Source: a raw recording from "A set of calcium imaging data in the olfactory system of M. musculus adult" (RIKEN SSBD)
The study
Two-photon GCaMP imaging in living adult mice of olfactory sensory neurons, their axon terminals in glomeruli, and mitral/tufted (M/T) cells. Activity is compared during nasal airflow (natural breathing, artificial sniffing or continuous flow) and during odors at several dilutions.

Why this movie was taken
It is one recording of many, not chosen for what it shows. A tracheotomized mouse is exposed to valeraldehyde 1:100 (inferred from the file label) for 12 s, with artificial sniffing at one cycle per 0.6 s (inferred). GCaMP3 reports calcium in M/T cells, probably dendrites in glomeruli (inferred). Both panels show the same 274 x 24 µm strip, 0.66 µm per pixel. Top: fluorescence. Bottom: dF/F against the mean of 48-53 s, blurred by 4 µm: black no change, red +30%, yellow +80%, white +150% or more, blue -25%, cyan -50%. The 294 frames, 0.095 s apart and each the mean of 3 scans, cover 48.0-75.9 s of an 81 s recording. Odor onset is not recorded; about 55 s is inferred. There is no motion or bleaching correction, so tissue shifts or focus drift can also alter dF/F.

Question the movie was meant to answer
Does fluorescence in this strip change around the odor exposure or with the sniff cycle, and if so where and when?

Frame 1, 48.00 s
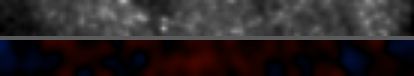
The strip probably crosses the dendritic tufts of mitral and tufted (M/T) cells in several neighbouring glomeruli of the olfactory bulb. In mice, each glomerulus gathers axons from sensory neurons that express one odorant receptor. These axons release glutamate onto M/T dendrites, while periglomerular and short-axon cells inhibit or reshape the response. Dendritic calcium, reported by GCaMP3, therefore combines receptor input with local inhibition. Many sensory neurons also respond to airflow pressure itself, so sniffing alone can drive M/T cells in time with the inhalations. Because the trachea is opened, nasal flow is separated from the animal's own breathing, and valeraldehyde will be added to an artificial rhythm to test which glomeruli are excited, suppressed or unaffected.

The odor has probably not yet arrived, and the M/T cells sit near their resting calcium level. GCaMP3 shows mottled neuropil with a few bright puncta, perhaps dendritic branches, broken by dimmer gaps that may be glomerular borders or vessels. Departures from baseline are weak: slightly raised in the central neuropil, slightly lowered in small patches and at the dim edges. This could be spontaneous or sniff-driven activity, but noise or slight tissue movement would look the same, and one frame cannot reveal a rhythm.

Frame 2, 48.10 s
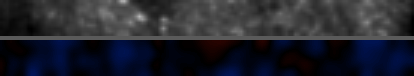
The M/T dendrites show no clear odor response here; they still appear to be near rest, before the inferred odor onset. Over about 0.1 s, GCaMP3 fluorescence slips from slightly above baseline to slightly below it across most of the strip, including both flanks, while only small patches in the central neuropil stay faintly raised. The bright puncta keep their places and the mottled texture is unchanged, so the same dendrites are probably still in view.

The drop is only a few percent. It could be the falling phase of a shared airflow-driven cycle: receptor axons in many glomeruli would pause together between inhalations, and GCaMP3 dims with a decay time of roughly 0.2 s in other cells (PMC4630588), so a loss of a few percent in one frame is plausible. That drive would also cross glomerular borders, because airflow, unlike odor, need not be specific to one receptor. A brief disturbance or simple noise would look the same in one step; only a dip recurring about every six frames would identify sniffing. The weak central rise seen earlier is therefore not yet evidence of activity.

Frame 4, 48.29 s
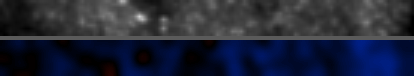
The M/T dendrites remain below their average calcium level across most of the strip, still before the inferred odor onset. The dip first deepens and spreads, then eases in the neuropil on one side, around the brightest puncta, while the far flank of the strip stays lowest. The central raised patch has largely gone, so it was not a sustained response.

The dip now spans several frames, which weakens my earlier suggestion of a brief disturbance or simple noise. A shallow decline over 0.2 s could be GCaMP3 dimming between inhalations, as receptor input pauses and calcium is pumped out of the dendrites. The uneven recovery might mean that glomeruli differ in airflow drive or inhibition, but slow focus drift could also dim one flank more. With the interval covering only about a third of a sniff cycle, a rebound in the next few frames, then repetition, is needed to implicate sniffing.

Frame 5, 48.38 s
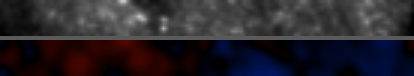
The M/T dendrites in the neuropil around the brightest puncta probably regain calcium here. GCaMP3 there swings from slightly below to slightly above baseline within 0.1 s, while the far flank also lifts but stays below baseline and a patch between them remains low. This is the rebound needed for sniff-driven activity: inhalation could drive receptor axons to release glutamate, and GCaMP3 can brighten this fast even though it dims more slowly.

The change of sign falls near the dim gap beside the puncta, so neighbouring glomeruli may differ in airflow drive, inhibition or timing within the sniff. A tilting focal plane could produce the same split, and the puncta change slightly in shape and sharpness, so movement remains possible. The rise is small, comparable to earlier frame-to-frame fluctuations, and less than one inferred sniff cycle has passed. A repeat in the same neuropil about 0.6 s later would favour sniffing.

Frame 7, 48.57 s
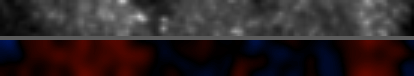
The M/T dendrites in two separate stretches of neuropil now hold calcium modestly above baseline, as expected if an inhalation has driven receptor axons to release glutamate there. GCaMP3 around the brightest puncta peaks near 48.5 s and then eases but stays raised. The far flank crosses from below to above baseline about one frame later and remains up, while the tissue between them hovers near baseline. Because both ends rise and the middle does not, the simple focal tilt I suggested earlier becomes less likely. Glomeruli may instead differ in airflow drive, inhibition or timing.

Movement is unlikely to explain the rise. The bright punctum beside the dim gap fades at the peak, then returns, but the texture across the strip shifts sideways by less than about 0.3 µm, and the surrounding rise outlasts that flicker. A small change of depth cannot be excluded. A dip and rise now fit within about one inferred sniff cycle, before the inferred odor onset. If sniffing drives them, both stretches should dim over the next few frames and rise again near 49.1 s.

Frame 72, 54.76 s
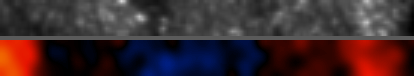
M/T dendrites at the two ends of the strip probably begin responding to valeraldehyde, slightly before the inferred onset. Up to this point airflow has been driving them: GCaMP3 in the bright-puncta neuropil, the middle and the far flank rises and falls together by about ±7% every 0.60 s, from the predicted peak near 49.1 s to the last one near 54.5 s, about ten sniffs after the first. Its regularity and shared timing support sniff-driven receptor input. The middle follows most of these sniffs, so its earlier lack of response was not fixed, while the neuropil just inside the flank hardly takes part (about ±2%).

The new pattern breaks that rhythm. As the middle sinks below baseline, the far flank climbs to about +20-25% and the dim edge beyond the bright neuropil jumps to about +40% within one or two frames. Receptor-specific glutamate release could excite these glomeruli selectively. The central dip is no deeper than the preceding trough, so it is not yet evidence of lateral inhibition.

The dim edge starts from low fluorescence, so its percentage is less certain, and movement could contribute, although most puncta stay in place. A rise that persists or grows over later sniffs would favour odor.

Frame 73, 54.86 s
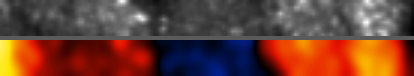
M/T dendrites on both sides of the strip are now strongly excited, very probably by valeraldehyde, while those in the middle are not recruited. Within 0.1 s, GCaMP3 in the far flank climbs from about +20% to +55%, and the neuropil just inside it goes from near baseline to about +40-50%, with small dendritic puncta emerging from the dimmer texture. The dim edge reaches about +80%, and the bright-puncta neuropil rises more weakly, to about +15%. These rises far exceed the earlier sniff-related swings, except in the bright-puncta neuropil, and the puncta largely keep their places, so focus drift is unlikely to be the main cause.

The inner neuropil lags the flank by up to a frame, perhaps because its receptors are less sensitive or its M/T cells reach threshold later in the sniff. The silent middle, about 70 µm wide and sharply bounded, fits one mouse glomerulus whose receptor binds the odor poorly. It stays slightly below baseline without deepening, so inhibition from its active neighbours remains unproven.

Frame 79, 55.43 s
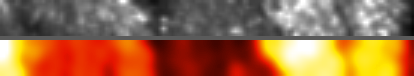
M/T dendrites throughout the strip are now excited, but with different timing, so valeraldehyde probably evokes a sequence across glomeruli within one sniff. GCaMP3 in the far flank peaks near +85% at 55.05 s, and the inner neuropil climbs to about +120% by 55.14 s, nearly +150% in its core. The bright-puncta neuropil follows to about +55%. The middle starts last, about 0.25 s after the bright-puncta neuropil, but both peak together near 55.24 s, the middle at close to +30%. My "silent middle" was therefore only late, and the inner neuropil's lag did not mean a weak response.

Weaker receptor input could delay the middle, as could early inhibition, although airflow drive may contribute. By 55.43 s the middle and bright-puncta neuropil are fading, while the flank, after easing, rises again about one inferred sniff after its first climb, probably with the next inhalation. The inner neuropil dips only to about +105%, suggesting prolonged dendritic excitation or slow GCaMP3 decay. These contrasting time courses across the dim gap support separate glomeruli and argue against shared focus drift.

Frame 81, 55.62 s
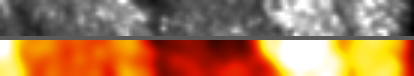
M/T dendrites are probably being driven by a second odor-laden inhalation, and the glomeruli join in roughly the same order as before. GCaMP3 in the flank was already climbing again. The inner neuropil follows at 55.52 s, passing +150% over a wider area, while the bright-puncta neuropil stays near +40% and rises to about +50% only at 55.62 s. The middle is still sinking at 55.52 s, briefly near baseline in one patch, then recovers slightly to roughly +20%. That rebound is close to frame-to-frame noise, but if the middle's lag is real, it should peak near 55.8 s.

A repeated order suggests that the delays come from each glomerulus's receptor sensitivity and local inhibition, rather than only from odor first reaching the nose. The inner dendrites start this sniff with calcium still high, so their larger response probably reflects summation with slow GCaMP3 decay, although rising odor concentration could add to it. The slanted border with the middle holds its place, consistent with a glomerular boundary.

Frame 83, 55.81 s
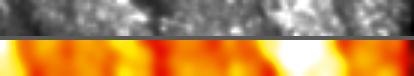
M/T dendrites in the middle glomerulus now fire their late response to the second sniff, at about the time predicted, so their lag is very probably real. GCaMP3 there climbs from about +20% to +35% and then to +50-60% by 55.81 s. The flank fades over the same two frames from about +90% to +60%, as if its calcium is already clearing. These opposite changes are hard to blame on focus drift. The flank-to-middle delay again spans at least 0.2 s, about a third of an inferred sniff.

The middle already exceeds its first-sniff peak near +30% and may still be rising, whereas the flank's two peaks were similar. Leftover calcium from the first sniff is small here, so stronger receptor input as odor builds up, or weakening early inhibition, probably contributes. The bright-puncta neuropil also rises, to about +60-80%, while the dim gap beside it lags, consistent with a glomerular border. The inner neuropil holds steady near +140-145%, and its core exceeds +150%, where the display can no longer show its sniff rhythm.

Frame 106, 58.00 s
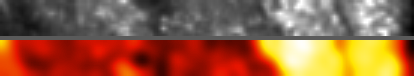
M/T dendrites are now settling from the strong early odor response into a smaller, sniff-locked one, and the glomeruli adapt unequally. At the matching sniff phase, about three inferred cycles on, GCaMP3 in the middle glomerulus peaks near +45% instead of +60%. The bright-puncta neuropil drops from about +60% to +45%, and the dim edge falls much further, from about +110% to +40%. The flank still peaks at about +90-100%, as high as at the start, and the inner neuropil stays strongly excited but now visibly oscillates, from about +130% down to +95%, higher in its core. Bleaching or a shared focus shift should not spare the flank this way.

Receptor desensitization or feedback inhibition of axon terminals by periglomerular cells could reduce glutamate release; inhibition within or between glomeruli could add to this. In anesthetized mice, habituation to a 30 s odor was traced mainly to the sensory neurons, because direct nerve stimulation still drove the glomeruli fully (PMC4585128). The movie cannot separate these. The early growth in the middle was therefore temporary.

The order persists: the flank and inner neuropil peak about 0.2 s before the middle, and by 58.00 s they are high again while the middle remains near its trough, about +20%, so adaptation has not erased the timing differences.

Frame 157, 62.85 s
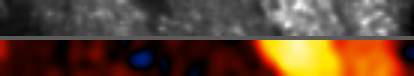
M/T dendrites have adapted further while valeraldehyde is probably still present, leaving the inner neuropil as the dominant responder. Over one sniff, its GCaMP3 signal now swings between about +100% and +65%, higher in its core. The flank reaches only about +50%, down from about +90% at 58 s, so its apparent resistance to adaptation was just a delay. The bright-puncta neuropil peaks near +25% and the middle near +15-20%, and both then fall almost to baseline. Little calcium carries over between their sniffs, and airflow alone may supply part of what remains.

The timing difference survives: the middle and bright-puncta neuropil peak at 62.47 s, about 0.2 s after the flank and inner neuropil, and bottom out as those rise again. Declining receptor input or growing inhibition could shrink the responses without abolishing this sequence. Small patches around the dim gap dip to about -10%, then recover with the next rise of the surrounding neuropil. Inhibition could do this, but the tissue has also shifted sideways by about 0.5 µm, which could dim a small punctum. Bleaching would lower every trough and peak alike.

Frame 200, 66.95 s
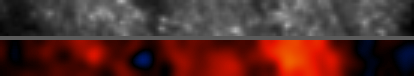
M/T dendrites are probably losing their odor drive, about 12 s after the response began, as expected if valeraldehyde is being shut off. Over the preceding 4 s the flank's peaks slipped further, from about +50% to +35%, and the inner neuropil's from about +100% to +85%, without losing their order. The last sniff looked ordinary: GCaMP3 peaked first in the flank and inner neuropil (about +35% and +85% at 66.47 s), and last in the middle and bright-puncta neuropil (about +20% near 66.7 s). The flank then falls to baseline by 66.95 s, where at nearly the same phase one sniff earlier it was still near +20%. The inner neuropil drops from about +75% to +35% in 0.3 s, plausible for GCaMP3 dimming without renewed receptor input.

The middle's peaks have stayed at about +15-20% since 62.5 s, so it has not adapted further; relief from inhibition by its weakening neighbours is possible, but airflow drive could suffice. It is still fading from its late peak. The dip by the dim gap vanishes and returns within the sniff, so bleaching alone does not explain it. If odor has gone, the flank should barely rebound near 67.1 s.

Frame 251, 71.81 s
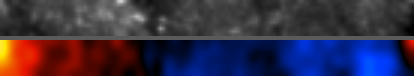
M/T dendrites have split into two states, probably because valeraldehyde has gone and the odor-excited glomeruli have swung below their resting calcium. The flank crosses baseline first, near 67.0 s, and the middle and inner neuropil near 67.4 s; all three then stay low, the flank at about -20%, the inner neuropil at -15% and the middle between -5% and -17%. The flank has lost even the airflow rhythm it showed before odor. Periglomerular and granule-cell inhibition could hold calcium down. So could weaker receptor release from adapted axons: in other mice, suppressed M/T calcium is usually matched by a fall in glutamate onto the same glomerulus (PMC8059884).

The bright-puncta neuropil instead strengthens its sniff rhythm, climbing from about +10% to +33% at 71.52 s and falling back by 71.81 s, while the dim edge swings between about +45% and +80% in step with it. This exceeds its late-odor peaks of about +20%, perhaps because it is released from inhibition by neighbours, with airflow supplying the drive. The middle keeps a faint rhythm of about ±3%, but its peaks now fall near the bright-puncta neuropil's troughs, so the two no longer respond together.

The divide follows the dim gap, and the puncta there move by only about 1 µm, arguing against sideways drift or bleaching alone. A lasting change of depth could still contribute to the steady part of the split.

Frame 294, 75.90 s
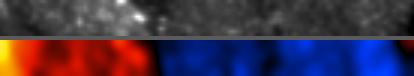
M/T dendrites keep their two post-odor states to the end of the movie, so the sniff rhythm probably continues without valeraldehyde. In the bright-puncta neuropil, GCaMP3 bottoms near +10% at 75.52 s, rises to about +30-35% by 75.71-75.80 s, and is falling again by 75.90 s. This peak comes seven sniffs after the one at 71.52 s, consistent with airflow driving receptor input. The swing, about ±12%, is nearly twice its size before odor, perhaps because inhibition is weaker.

The flank and inner neuropil remain about 20% and 15% below baseline, with little recovery in 4 s and almost no rhythm. The middle keeps its faint one: it nears baseline at 75.52 s, then sinks to about -12% as the bright-puncta neuropil rises. These two peaked together during odor, so sniff-locked inhibition may now dominate the middle, or weak airflow drive may simply reach it about 0.2 s earlier in the sniff.

The dim edge swings between about +50% and +85%. No sideways movement in time with the sniff is detectable, so such movement is unlikely to create the opposite swings. A slow change of depth could still offset the steady levels, but the same strip ends in the same split, with similar borders, in three other recorded trials, which favours a lasting change in the glomeruli.

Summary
In the olfactory bulb, receptor axons release glutamate onto mitral/tufted (M/T) dendrites inside glomeruli, and local interneurons shape the resulting calcium signal, reported here by GCaMP3. Before odor, airflow drives the bright-puncta neuropil, middle and flank together, by about ±7% every 0.60 s; the inner neuropil hardly follows. From about 54.7 s, almost certainly because valeraldehyde arrives, the dim edge, flank and inner neuropil are excited first, and the bright-puncta neuropil and then the middle follow. The inner neuropil reaches about +145%, above +150% in its core. On later sniffs the flank and inner neuropil keep peaking about 0.2 s before the other two, suggesting several glomeruli with different input or inhibition. By 62.85 s, the middle and bright-puncta neuropil fall almost to baseline between sniffs, while the inner neuropil still swings between about +100% and +65%. The excitation collapses at about 67 s, roughly 12 s after it began. Afterwards the middle, inner neuropil and flank stay about 5-20% below baseline, while the bright-puncta neuropil and dim edge stay raised and strongly rhythmic to 75.9 s.

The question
The movie answers clearly that fluorescence changes around the odor: the rise at 54.7-55.4 s and the collapse near 67 s are large, regionally distinct and about 12 s apart. It also follows the sniff cycle. Before odor, one 0.60 s rhythm explains about 75-85% of the variance in the bright-puncta neuropil, middle and flank, all in phase. During odor the rhythm is larger, and the regions split in time: the flank leads the bright-puncta neuropil by about 0.22 s and the inner neuropil by about 0.18 s, while the middle nearly matches it. After odor the bright-puncta neuropil keeps ±11-12%, the middle about ±3-5% with earlier peaks, and the flank and inner neuropil almost none. Odor onset, sniff timing and cell identity are inferred, but three other trials of the same strip show the same in-phase rhythm, flank lead and post-odor split.

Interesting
1. Odor turns a shared rhythm into a sequence. Compared with the pre-odor rhythm, the bright-puncta neuropil peaks about 0.15 s later. This could encode odor identity. Tufted and mitral cells can differ in sniff timing (PMC7378796), though another study found them highly overlapping (PMC6597857), and glutamate input itself varies in latency between glomeruli (PMC8059884). Because these regions were in phase before odor, cell type alone is a weak explanation. I am confident of the delay, not its cause. Recorded sniffs, several concentrations and cell-type-specific GCaMP would test it.

2. Adaptation is unequal: the middle and bright-puncta neuropil weaken by 58 s, the flank only later, and the inner neuropil stays strongest, losing about 40% of its peak while the others lose about two thirds. Receptor desensitization or presynaptic inhibition could differ between glomeruli; habituation in anesthetized mice was mainly peripheral (PMC4585128). Confidence is fairly high for the pattern, low for its cause. Imaging receptor axons and M/T dendrites together, with and without GABA-B block, would separate these.

3. After odor, neighbouring neuropil splits into suppressed and raised states, possibly a lasting shift in inhibition or loss of drive from adapted receptor axons. In another trial the flank fell below baseline by about 59 s, while the inner neuropil was still strongly excited, so suppression need not wait for odor to end. Confidence is moderate: the split recurs in all four trials, but the tissue also slides by about 1 µm in each, puncta near the dim gap blur at 62.85 s and sharpen again by 75.90 s, and depth is not tracked. Blank-air controls, a calcium-independent reference fluorophore and volumetric imaging would decide.

